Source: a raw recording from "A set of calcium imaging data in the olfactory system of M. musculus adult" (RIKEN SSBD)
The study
Two-photon GCaMP imaging in living adult mice of olfactory sensory neurons and of mitral/tufted cell dendrites in olfactory bulb glomeruli, under controlled nasal airflow. The collection varies airflow rate, odor, dilution, and periodic versus continuous airflow; each movie is one trial.

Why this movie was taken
One trial with beta-citronellol 1:100 (dilution inferred from the file name) in a tracheotomized mouse, with artificial sniffing at one cycle per 0.6 s (inferred). GCaMP3 is in mitral/tufted cells (dendrites in glomeruli, inferred). Both panels show the same 509 x 509 µm field, 1.99 µm per pixel. Left: fluorescence, gray, fixed contrast. Right: dF/F against the mean of 48-53 s: black no change, red +30%, yellow +80%, white +150% or more (clipped), blue -25%, cyan -50%. 88 frames, 0.429 s apart, cover 39.9-77.3 s of 81 s. Stimulus times are not recorded; onset near 55 s is inferred from other trials sampled in the series. Frames are 3-frame running means and blurred, without motion or bleaching correction. Sniffs cannot be resolved; flicker or banding may be aliasing. The trial may be uneventful.

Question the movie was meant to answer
Does mitral/tufted cell calcium change in this field around the odor period, and if so where, when, in which direction and for how long?

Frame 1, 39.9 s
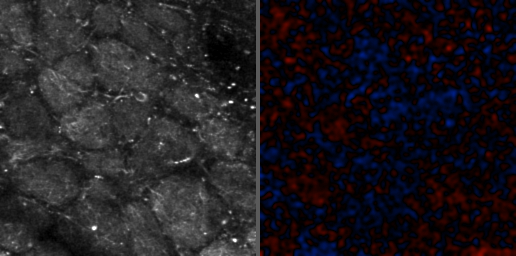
The mitral and tufted cells rest here before the inferred odor onset, their apical dendritic tufts packed into roughly 15 to 20 glomeruli, rounded territories about 100 µm across and separated by darker gaps where periglomerular cells and other unlabelled tissue probably lie. GCaMP3 fills the tufts as fine, diffuse neuropil, and the brighter threads running between or across glomeruli are probably labelled dendrites or other processes.

From other work, each glomerulus collects axons from sensory neurons expressing one odorant receptor. Their glutamate excites the tufts, directly and through external tufted cells, while periglomerular and short-axon cells inhibit them, so an odor can raise calcium in some glomeruli and lower it in others. Because the tracheotomy separates breathing from nasal airflow, the experimenter sets the sniffing, and the trial asks which glomeruli beta-citronellol recruits or suppresses.

No glomerulus is strongly active now. Calcium differs from the later 48-53 s reference only weakly, mostly as fine-grained noise. A few faint, broader patches lie slightly above it, including one over a central-left glomerulus, or slightly below it. These may be spontaneous or airflow-driven fluctuations, but slow drift or slight tissue movement could produce them too, so they set the background any odor response must exceed.

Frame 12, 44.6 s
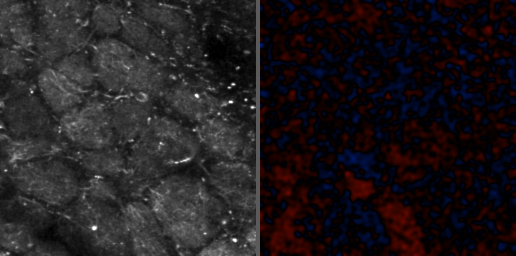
Single glomeruli now show brief calcium rises about 10 s before the inferred odor onset. By 40.8 s the tufts of the oval lower-left glomerulus and its small right-hand neighbour rise together, the oval by about 10% and the small one by about 17%. Both have largely faded by 41.6 s, the small one more slowly, leaving a faint elevation in the large one. By 44.6 s the small glomerulus is modestly up again, by about 8%, without a comparable rise in its former partner. The narrow streaked glomerulus below and to its right has gone from slightly below reference at 41.6 s to about 7% above it.

These signals fill glomerular outlines while the anatomy stays in place, so drift or movement now explains them less well. Each is probably a synchronized burst of sister mitral/tufted cells; elsewhere, gap junctions, shared glutamate and external tufted cell bursting provide such coupling. Airflow-driven sensory input could also trigger them: basal glomerular activity in awake mice depends on it as well as on cholinergic input (PMC13116878), although in rats blocking the olfactory nerve left most spontaneous bulb firing unchanged (PMC3166066). The faint dip just above the small glomerulus might be inhibition, but is close to noise.

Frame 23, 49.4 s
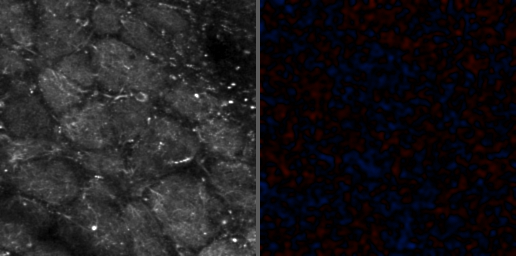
The tufts of the oval lower-left glomerulus burst again, still before the inferred odor onset, then fall quiet. Calcium fills its outline by 46.3 s and peaks about 13% above reference at 46.8 s, when the small right-hand neighbour joins at about 9%. Both are nearly back by 47.6 s. The neighbour's earlier rise had already weakened by 45.5 s, and the streaked glomerulus faded more gradually. Next, at 48.1-48.5 s, the streaked upper-left glomerulus rises alone by about 5%, so spontaneous activity is not confined to this pair.

This second joint event, about 6 s after the first, strengthens the case for synchronized sister-cell bursting. The pair is probably linked by shared input or short-axon/external tufted cell circuits, but only loosely, since the neighbour also rises alone and here appears to lag; frame averaging makes that lag uncertain. A response locked to every sniff would not leave such long gaps.

At 48.5 s the small glomerulus dips about 5% below reference. This could be post-burst inhibition, or a later burst raising its 48-53 s mean. The calm at 49.4 s falls inside that reference window, so it is partly expected.

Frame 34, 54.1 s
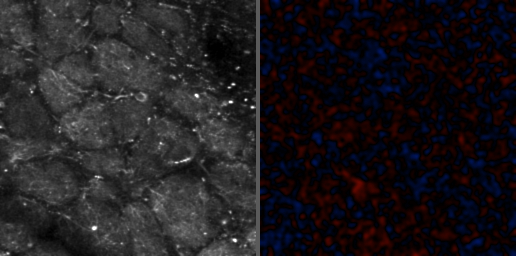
The small right-hand neighbour of the oval lower-left glomerulus becomes active again just before the inferred odor onset, with at most a weak contribution from the oval itself. Through 51.1 s no glomerulus shows sustained activity. At 51.9-52.4 s the oval's tufts sit about 3% below reference. By 53.2 s the neighbour reaches about 7%, while the oval regains only about 3% above reference, barely beyond its baseline fluctuation. By 54.1 s the oval is back to reference and the neighbour stays up.

The joint events near 41 and 47 s are clear, but this one is doubtful, so a slow, intrinsic bursting rhythm driven by external tufted cells is only a guess. Activity in the neighbour without much from its partner fits the loose coupling already seen. Since onset is inferred, early odor input cannot be excluded, but the neighbour's repeated earlier rises argue against it.

A central-right glomerulus rises faintly at 53.2 s, and the streaked upper-left one dips faintly from 51.9 to 53.2 s; both are near background.

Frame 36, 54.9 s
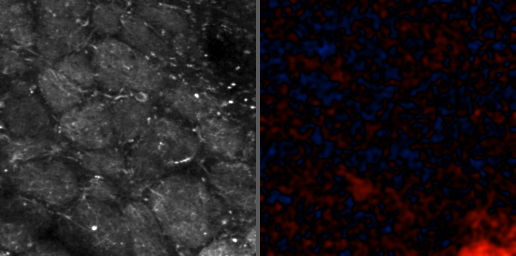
The tufts of a glomerulus cut off by the lower-right edge of the field now switch on, probably the first odor-evoked response. They were at background through 54.5 s, and at 54.9 s calcium fills the visible part of this glomerulus to roughly 20-25% above reference. Because frames are averaged over three, the true onset could be one frame later and the rise steeper.

This site took no part in the earlier bursts, and its timing matches the inferred onset near 55 s. Beta-citronellol reaching sensory neurons with a sensitive receptor, whose glutamate then drives the sister mitral/tufted cells, fits best. A spontaneous burst remains possible until its duration is seen.

A weaker rise of about 10% extends into the tissue just above, which could be adjoining dendrites, a second glomerulus starting up, or out-of-focus light. The small lower-left neighbour stays modestly elevated, near 8%, continuing its pre-odor activity, while most other glomeruli remain near background, so recruitment is local so far.

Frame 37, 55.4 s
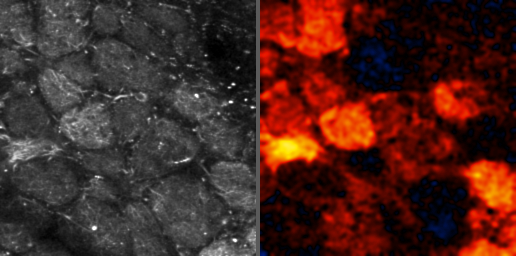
Beta-citronellol has probably reached the epithelium, because mitral/tufted tufts in many separate glomeruli now raise calcium together within about one frame. The streaked glomerulus at the left edge leads, at roughly 60-75% above reference. The rounded central-left one, those at the upper left, one at centre-right and one at the lower-right edge reach roughly 30-45%. Each rise largely fills a glomerular outline, as expected if sensory axons release glutamate onto all sister cells' tufts.

Other glomeruli move very slightly the opposite way: the large upper-central one and the large one left of the active lower-right pair fall about 2% below reference. These dips match glomerular territories, but are small. Lateral inhibition through short-axon and periglomerular cells could cause them, and so could less sensory glutamate: in mice, suppressed mitral/tufted calcium is nearly always accompanied by reduced glutamate input (PMC8059884).

The bursting oval rises only about 6% and its small neighbour about 17%, so the pair may be weakly driven too. The lower-right corner's lead, which I called local recruitment, may instead reflect line-by-line scanning that samples the bottom of the field last.

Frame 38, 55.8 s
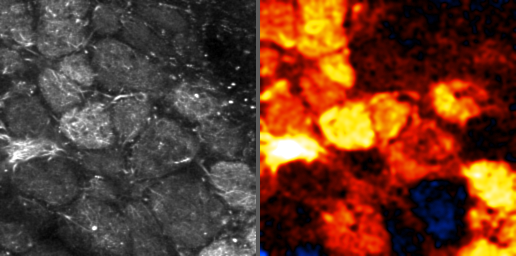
The odor response strengthens and recruits more glomeruli, so beta-citronellol probably still drives glutamate release from several receptor types' axons. Calcium in the core of the left-edge streaked glomerulus reaches the display limit, at least 150% above reference, and the rounded central-left one roughly doubles its rise to about 90%. Upper-left, centre-right and lower-right glomeruli also climb.

A second group joins about one frame later: the small glomerulus below the upper-left group jumps to about 73%, and the central-left one's right-hand neighbour to about 60%. Lower-affinity receptors or early inhibition could delay them. The large central glomerulus rises more weakly and patchily, to about 30%, perhaps because only some of its tufts are driven.

The large glomerulus left of the lower-right pair falls further, to about 5% below reference, and its dip now fills its territory beside strongly active neighbours. That arrangement fits lateral inhibition, but reduced sensory drive would look the same. The upper-central dip, however, has reversed to about 8% above reference, so I gave it too much weight; it was brief inhibition at most, and scattered light may contribute to the reversal.

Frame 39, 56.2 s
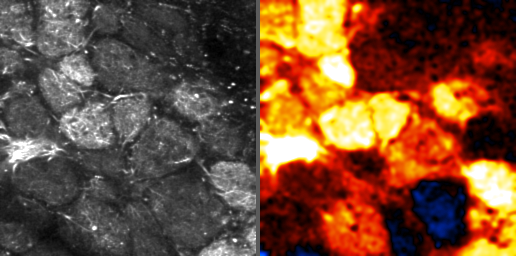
The late-joining glomeruli now match or overtake the early ones, so their tufts were delayed rather than weakly driven, which makes low-affinity receptors a less complete explanation. The right-hand neighbour of the central-left glomerulus climbs from about 60% to 110%, nearly equal to its partner, and the small one below the upper-left group nears or reaches the display limit. Feedforward inhibition that is later overcome, or input building over successive sniffs, could produce such catching up. Growth is slower in the early central-left glomerulus, although frame averaging and GCaMP3 kinetics stretch every rise. Even the bursting oval and its small neighbour rise, to about 15% and nearly 30%, though light from strongly active tissue beside them may contribute.

Centre-right tufts remain uneven, strong on one side and weak on the other, and the large central glomerulus gains only patchily, so sister tufts may not share drive equally.

Suppression deepens too, but stays small: the large lower-right glomerulus falls to about 7% below reference, while the narrow streaked glomerulus beside it is only just starting to dip. The upper-central glomerulus instead sits about 12% above reference, so whatever lowers calcium, inhibition or withdrawn sensory drive, is selective.

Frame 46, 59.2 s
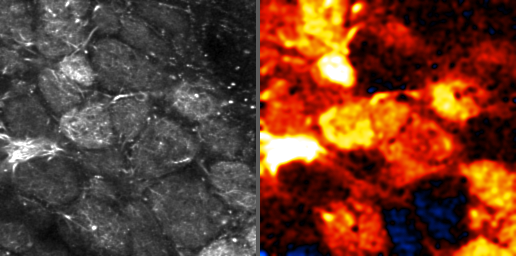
The odor response has peaked and is now shaped glomerulus by glomerulus, so its decline probably reflects local adaptation or inhibition more than simple loss of odor. The late-joining right-hand neighbour of the central-left glomerulus overtakes its partner at 56.7-57.1 s, then drops fastest, to about 55% by 59.2 s, while the partner eases to about 80%. Upper-left and lower-right tufts also fade. Centre-right tufts ease from about 100% to 85%, uneven as before, and the left-edge glomerulus stays at the display limit, where a decline would be hidden. The bursting oval peaks near 20% at 57.1 s and falls back by half, whereas the elongated glomerulus near the top, almost silent at 56.2 s, climbs to about 24%.

Receptor adaptation, presynaptic inhibition of sensory terminals, or growing periglomerular inhibition of the tufts could produce such unequal decay; odor offset alone would be expected to lower them all, and would not recruit a new one. Glutamate input itself can adapt or build up differently in each glomerulus (PMC8059884).

Suppression in the large lower-right glomerulus is deepest near 56 s, about 7% below reference, and eases to about 3% as its active neighbour fades, consistent with lateral inhibition. Yet the narrow glomerulus beside it sinks over the same seconds to about 4-5% below, so one shared inhibitory source is unlikely.

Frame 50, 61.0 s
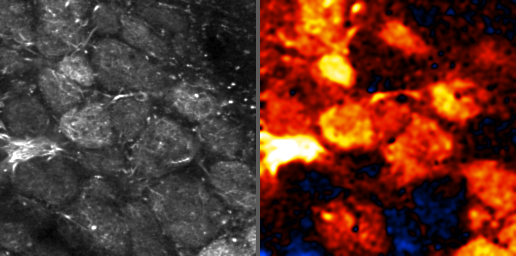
The glomerular map is still being reshaped rather than simply switching off: one group of tufts gains calcium while others lose it. The elongated glomerulus near the top, right of the midline, climbs steadily from about 25% to just over 40% above reference, filling its outline. Persistent odor input reaching a slow or low-affinity channel, or release from inhibition, could produce this late recruitment. The large central glomerulus holds near 40%.

Meanwhile the small glomerulus below the upper-left group leaves the display limit, to about 98%, the central-left pair keeps fading, its right-hand member to just under 30%, and the lower-right active glomeruli weaken.

The bursting oval and its small neighbour lose their modest rises and return toward reference, the neighbour from about 21% to 7%, so the pair's odor drive was brief. Suppression of a few percent persists in the large lower-right glomerulus although its active neighbour has faded, which weakens my earlier link between the two: inhibition from several glomeruli, reduced sensory drive, or slow recovery fits better.

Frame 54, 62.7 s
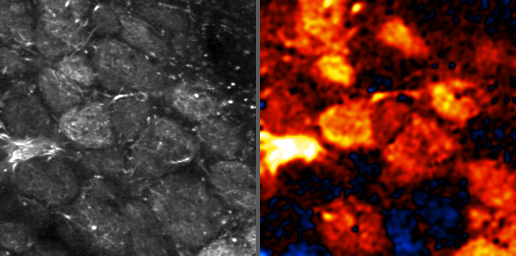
Most responding tufts now lose calcium slowly, but their activity persists about 7 s after onset. GCaMP3 decays in roughly a second or less in other neurons, so input is probably still arriving rather than the indicator merely clearing.

The decline remains unequal. The small glomerulus below the upper-left group eases from nearly 100% to about 70%, and the central-left pair's right-hand member slips to about 20%, while its partner drops only slightly, to 50-55%. The rounded glomerulus above the left-edge streaked one and the large central one also weaken. Odor offset would be expected to lower them together, so glomerulus-specific adaptation or inhibition still fits best, although differing offset kinetics could contribute.

The elongated top glomerulus climbs only a little further, to just under 50%, so its late recruitment is reaching a plateau, and the streaked lower glomerulus left of the narrow one also stays elevated, near 25%. The large lower-right glomerulus and its narrow neighbour remain about 3% and 6% below reference with no clear rebound, suggesting that inhibition, or reduced drive, is also sustained.

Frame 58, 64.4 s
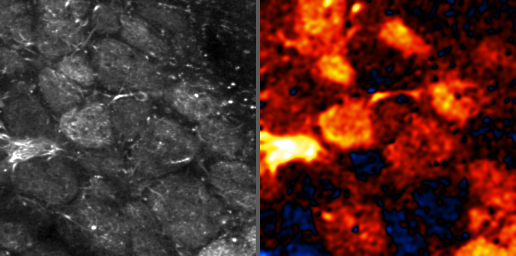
The response is narrowing to fewer glomeruli, because weakly driven tufts are losing calcium while several strongly driven ones hold. The large central glomerulus stays near 30% above reference until about 63.5 s, then eases to roughly 20% by 64.4 s. The right-hand neighbour of the central-left glomerulus sinks toward baseline, while its partner stays near 50-55%. The rounded glomerulus above the left-edge one also fades, whereas the elongated top glomerulus keeps its late plateau near 50%.

Odor therefore probably still reaches the epithelium about 9 s after onset. Adaptation or inhibition may be silencing marginal channels first, although falling odor concentration would also drop low-affinity channels before sensitive ones, so early odor clearance cannot be excluded.

The bursting oval's small neighbour, silent at 63.1 s, rises to about 11% by 64.4 s while its surroundings fade, which looks like the pre-odor bursts rather than renewed odor drive. A small territory just above it dips by about 4% at the same time, possibly inhibited by that activity. Suppression in the large lower-right glomerulus becomes slightly shallower after 63.5 s, but this is barely beyond its fluctuation and not a clear recovery.

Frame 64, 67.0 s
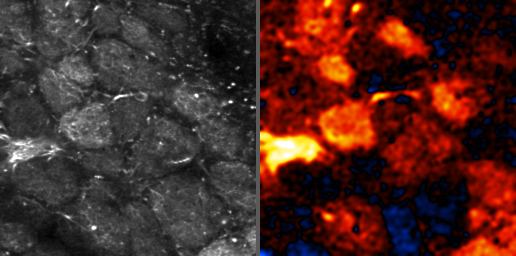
The tufts continue their slow, unequal decline with no abrupt shared fall, so weakening odor drive, adaptation or inhibition remain possible, and odor offset still cannot be placed about 12 s after onset. The large central glomerulus holds near 20-25% above reference until 66.6 s, then dims at 67.0 s. Upper-left tufts and the small glomerulus below them ease further, whereas the central-left glomerulus stays near 45-50% and the brightest part of the left-edge one near 130%, as expected if strongly driven channels retain most input.

Against this decline, the oval's small neighbour peaks at about 16% at 65.3 s, with the oval itself up at about 8%, and both fall back by 66.6 s. The pair therefore still fires together while odor drives other glomeruli, so the odor response does not abolish their coupling.

Suppression now separates between neighbours. The large lower-right glomerulus dips most evenly at 65.3 s, to about 5% below reference, then drifts back slightly, while the narrow one beside it sinks to its lowest level so far, about 8%. Their inhibition or lost drive is therefore probably at least partly independent, although one recovery this small may not last.

The dip just above the small neighbour fades after 65.3 s, along with that glomerulus's burst, as expected if the two were linked.

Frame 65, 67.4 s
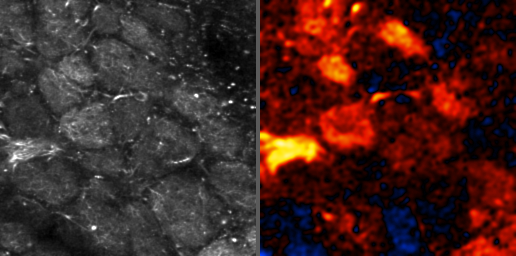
Beta-citronellol drive has probably begun to end, about 12 s after the inferred onset, because tufts in several separate glomeruli now lose calcium together within a frame, faster than in the preceding slow decline. The central-left glomerulus falls from about 47% to 29% above reference, more in its core than along its lower rim. The left-edge glomerulus drops clear of the display limit, and centre-right, large central and lower-right tufts dim too. Such a shared fall fits falling glutamate release at odor offset better than separate adaptation in each glomerulus, although a brief, widespread inhibition could look similar until the decline continues.

The elongated top glomerulus and the small one below the upper-left group hold near 45-50%. Their channels may retain input longer, but line scanning samples the top of the field first, so they could simply show the fall a frame later.

The large lower-right glomerulus is now close to reference, while its narrow neighbour stays about 6% below, so its inhibition or lost drive has not yet lifted with the fading excitation.

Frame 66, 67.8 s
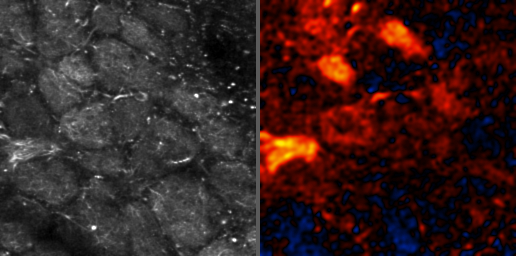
Odor drive is probably ending, because the shared fall continues in the same tufts that began it, which argues against a brief, widespread inhibition. The central-left glomerulus drops from about 29% to 16% above reference, centre-right tufts fall to about 20%, and those at the lower right nearly reach baseline. The left-edge glomerulus eases to about 50%. Frame averaging stretches this decline, so glutamate release may have stopped more abruptly.

The small glomerulus below the upper-left group stays near 46%, and the elongated top one eases only to about 40%. I was probably wrong to offer line scanning as an explanation for these two, since a one-frame delay should have ended by now. Lingering odor at sensitive receptors, slower sensory-neuron offset or prolonged external tufted cell activity could sustain them.

The bursting oval moves the other way, rising to about 9% while its neighbours collapse, either a spontaneous burst or release from inhibition. The narrow lower-right glomerulus remains suppressed without rebound while active tissue nearby falls silent, so its inhibition or lost drive outlasts local excitation, at least briefly.

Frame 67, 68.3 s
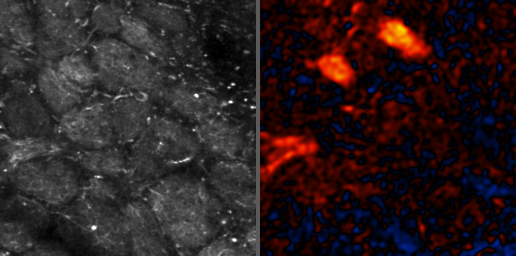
The odor response collapses across most of the field, so glutamate drive to these tufts has probably stopped. Central-left, centre-right and upper-left tufts are now back near reference, and the left-edge glomerulus falls from about 50% to 20%, leaving activity mainly along its streaked processes. The central-left tufts lost calcium in three roughly similar steps, from 47% to around 3%, which a three-frame average would make of an almost sudden drop, so their calcium probably fell within about a frame of odor offset.

The elongated top glomerulus instead gains calcium, from about 40% to 50%, as its competitors fall silent. Release from inhibition could do this, although its level has wavered by several percent before. The small one below the upper-left group eases only slightly, to about 40%. A thin process running up from the small one also stays elevated, probably a dendrite of its active cells. Lingering odor or self-sustained external tufted activity could maintain both.

The narrow lower-right glomerulus is less evenly suppressed, perhaps starting to recover, while the formerly active tissue near that edge dips slightly, a possible post-excitatory undershoot.

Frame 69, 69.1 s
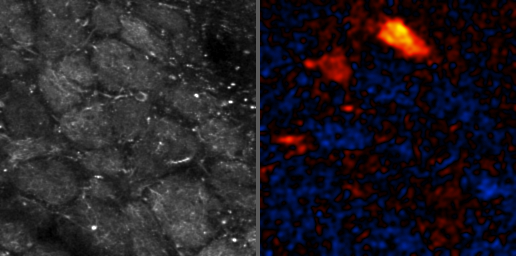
The tufts that beta-citronellol excited are now moving into post-odor inhibition or recovery, and one glomerulus becomes more active. The elongated top glomerulus reaches about 54% at 68.7-69.1 s, higher than at any time during the odor, so its calcium peaks after the other channels have shut off. Release from inhibition they imposed would explain this, though lingering ligand or intrinsic firing must still sustain it.

The central-left glomerulus slips below reference by 68.7 s, and by 69.1 s a dip of about 3-4% spans much of its territory. After-hyperpolarization or lingering periglomerular inhibition could cause this. Weak dips elsewhere leave slight drift or bleaching possible too.

The small glomerulus below the upper-left group falls from about 40% to 17%, so its persistence was a slower offset of about a second, not stable self-sustained activity. A short process beside it now outshines its tufts. Left-edge activity shrinks to a few streaks.

The large lower-right glomerulus rises faintly but coherently, about 2-4% above reference at 68.7-69.1 s, which suggests release from inhibition, perhaps with slight rebound. The narrow one beside it stays about 4% below, so it does not share this release.

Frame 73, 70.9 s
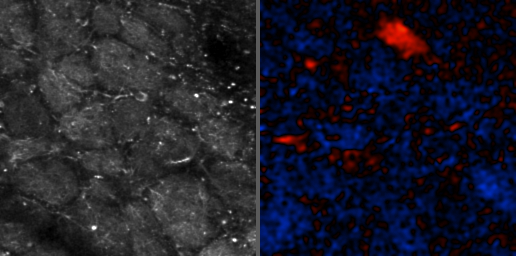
Even the longest-lasting channel is now losing its drive. The elongated top glomerulus holds near 50% above reference at 69.6 s, then its tufts decline steadily to about 23% by 70.9 s. This is slower than the near one-frame collapse elsewhere, so glutamate release or external tufted firing probably wanes gradually. Slow ligand clearance could explain this: some glomeruli receive glutamate that outlasts the odor and returns slowly to baseline (PMC8059884). The graded decline makes a stable self-sustained state less likely.

The small glomerulus below the upper-left group nears baseline, yet the compact process beside it stays near 25%, and some left-edge streaks persist. These thicker structures may clear calcium more slowly than fine tufts, or belong to cells still firing.

The central-left and right-edge glomeruli, both formerly odor-excited, remain about 5% and 8% below reference, consistent with lingering inhibition or after-hyperpolarization, but weak dips now spread so widely that bleaching or drift may contribute. The bursting oval and its neighbour also dip, by about 6% at 70.4 s. The large lower-right glomerulus's faint rise has vanished by 70.0 s, so any rebound was brief.

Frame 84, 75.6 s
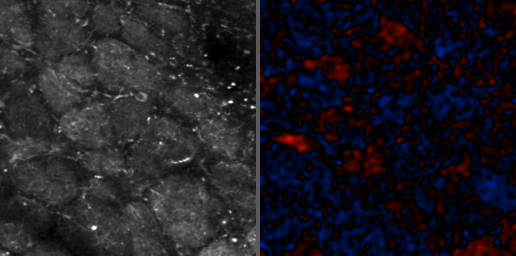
The network is returning to its spontaneous state. The bursting oval and its small right-hand neighbour fire together again at 73.9-74.3 s, weakly, at about 5-6% each, and fade by 74.7 s. The neighbour had already risen alone at 71.7 s. This is the loose coupling seen before the odor and once during it, so their circuit, probably external tufted cells, keeps its own timing through the odor response.

The central-left tufts recover from their dip to near reference by about 73 s, roughly 5 s after their collapse, as expected if after-hyperpolarization or periglomerular inhibition wears off. Bleaching cannot reverse, so it does not explain that dip. It or a slight focus change could still explain the few percent by which centre-right tufts stay low; the right-edge glomerulus recovers only partly. The narrow lower-right glomerulus stays about 4-7% below reference until 75.2 s and reaches it only about 8 s after odor offset.

The elongated top glomerulus decays gradually to about 6% above reference, fitting slow ligand clearance or waning tufted activity, while left-edge streaks persist. The lower-right corner and, by 75.6 s, the small glomerulus below the upper-left group rise weakly, probably spontaneously.

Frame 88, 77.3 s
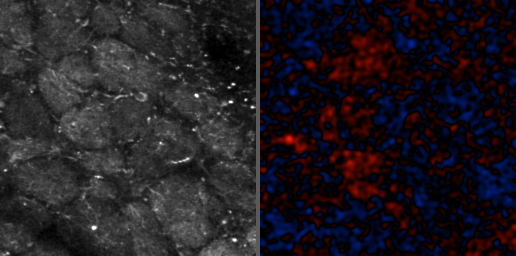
The longest odor response has now ended, leaving mainly weak, apparently spontaneous activity. The elongated top glomerulus stays slightly elevated through 76.0 s, then fades to near reference by 76.9-77.3 s, about 9 s after most other tufts collapsed. Slow ligand clearance or waning external tufted firing remains plausible. The left-edge streaks shrink but persist.

Other tufts rise weakly at 76.9-77.3 s: the upper-central glomerulus most broadly, patchy parts of the central-left one, the territory below it and the bursting oval's small neighbour. The oval itself stays quiet, so their coupling is again loose. Near-simultaneous rises in separate glomeruli suggest shared sensory, airflow-driven or centrifugal input, but at only about 4-9%, and seen just as the record ends, a slight focus shift could contribute. The lower-right corner's rise peaks near 76.0 s and fades, as a brief burst would.

The right-edge glomerulus remains about 4% below reference, so recovery is incomplete: lasting inhibition, reduced drive and slow drift cannot be separated before the record ends.

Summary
Each glomerulus gathers sensory axons that, from other work, share one odorant receptor; their glutamate excites the mitral/tufted tufts seen here, while local interneurons can suppress them. Before the odor, the lower-left oval glomerulus and its small right-hand neighbour rose together by about 10-17% near 41 and 47 s, probably through external tufted cells; a third event near 53 s is doubtful. From about 55 s, tufts in many glomeruli gained calcium within roughly a frame. The left-edge glomerulus reached the display limit, others joined slightly later, and a large lower-right glomerulus fell by about 7%. From about 57 to 67 s the map was reshaped: most tufts faded unequally, whereas the elongated top glomerulus was recruited slowly to nearly 50%, so local adaptation, inhibition or changing glutamate input probably modified the response. At 67.4-68.3 s most remaining excitation collapsed together, probably at odor offset. The top glomerulus instead rose briefly to about 54% and faded only by about 77 s. Some post-odor dips recovered. The oval and its neighbour also rose together during the odor, near 65 s, and after it, at 73.9 s.

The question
Yes: mitral/tufted calcium changes in both directions, with strong increases and small decreases. Peaks of roughly 100% to over 150% fill left-edge, central-left, upper-left, centre-right and lower-right glomeruli, starting at 54.9-55.4 s; others reach 20-50%. Many last about 12 s, though some fade earlier, and the top glomerulus outlasts the collapse by about 9 s. Decreases of under 10% occupy the large lower-right glomerulus, deepest near 56 s and gone by about 67.4 s, and its narrow neighbour, deepest near 66 s and back only by about 76 s. The frames at 55.4, 62.7 and 67.8 s show this best. The movie answers where, when and direction clearly for the increases, but duration and cause only partly: stimulus times are inferred, the left-edge peak is clipped, and one trial lacks an odorless control.

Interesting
1. The top glomerulus starts late, reaches its highest calcium just after the others collapse, and ends late. Slow ligand binding or clearance, prolonged external tufted firing, or release from inhibition by other glomeruli could contribute; glutamate input that builds slowly or outlasts the odor is known in other glomeruli (PMC8059884). The timing is clear, the cause unknown. Imaging its sensory axons alongside its tufts, across concentrations, would separate input from circuit effects.

2. The oval and its small neighbour rise together before, during and after the odor, and the neighbour also rises alone. Shared input or short-axon cells may couple them loosely, and the odor response does not abolish this. I am confident of the events near 41, 47 and 65 s, but not of a rhythm. Long odor-free recordings with airflow on and off, then gap-junction or glutamate blockers, would test this.

3. The two suppressed lower-right territories follow different time courses, and suppression outlasts the fading of an active neighbour. This suggests separate inhibitory sources or reduced sensory drive; the latter deserves equal weight, because suppressed mitral/tufted calcium usually comes with reduced glutamate input (PMC8059884). I am moderately sure of the difference, but drift, focus or bleaching could distort changes this small. Repeated trials with motion correction, glutamate or sensory-axon imaging and local GABA-receptor block would distinguish these.

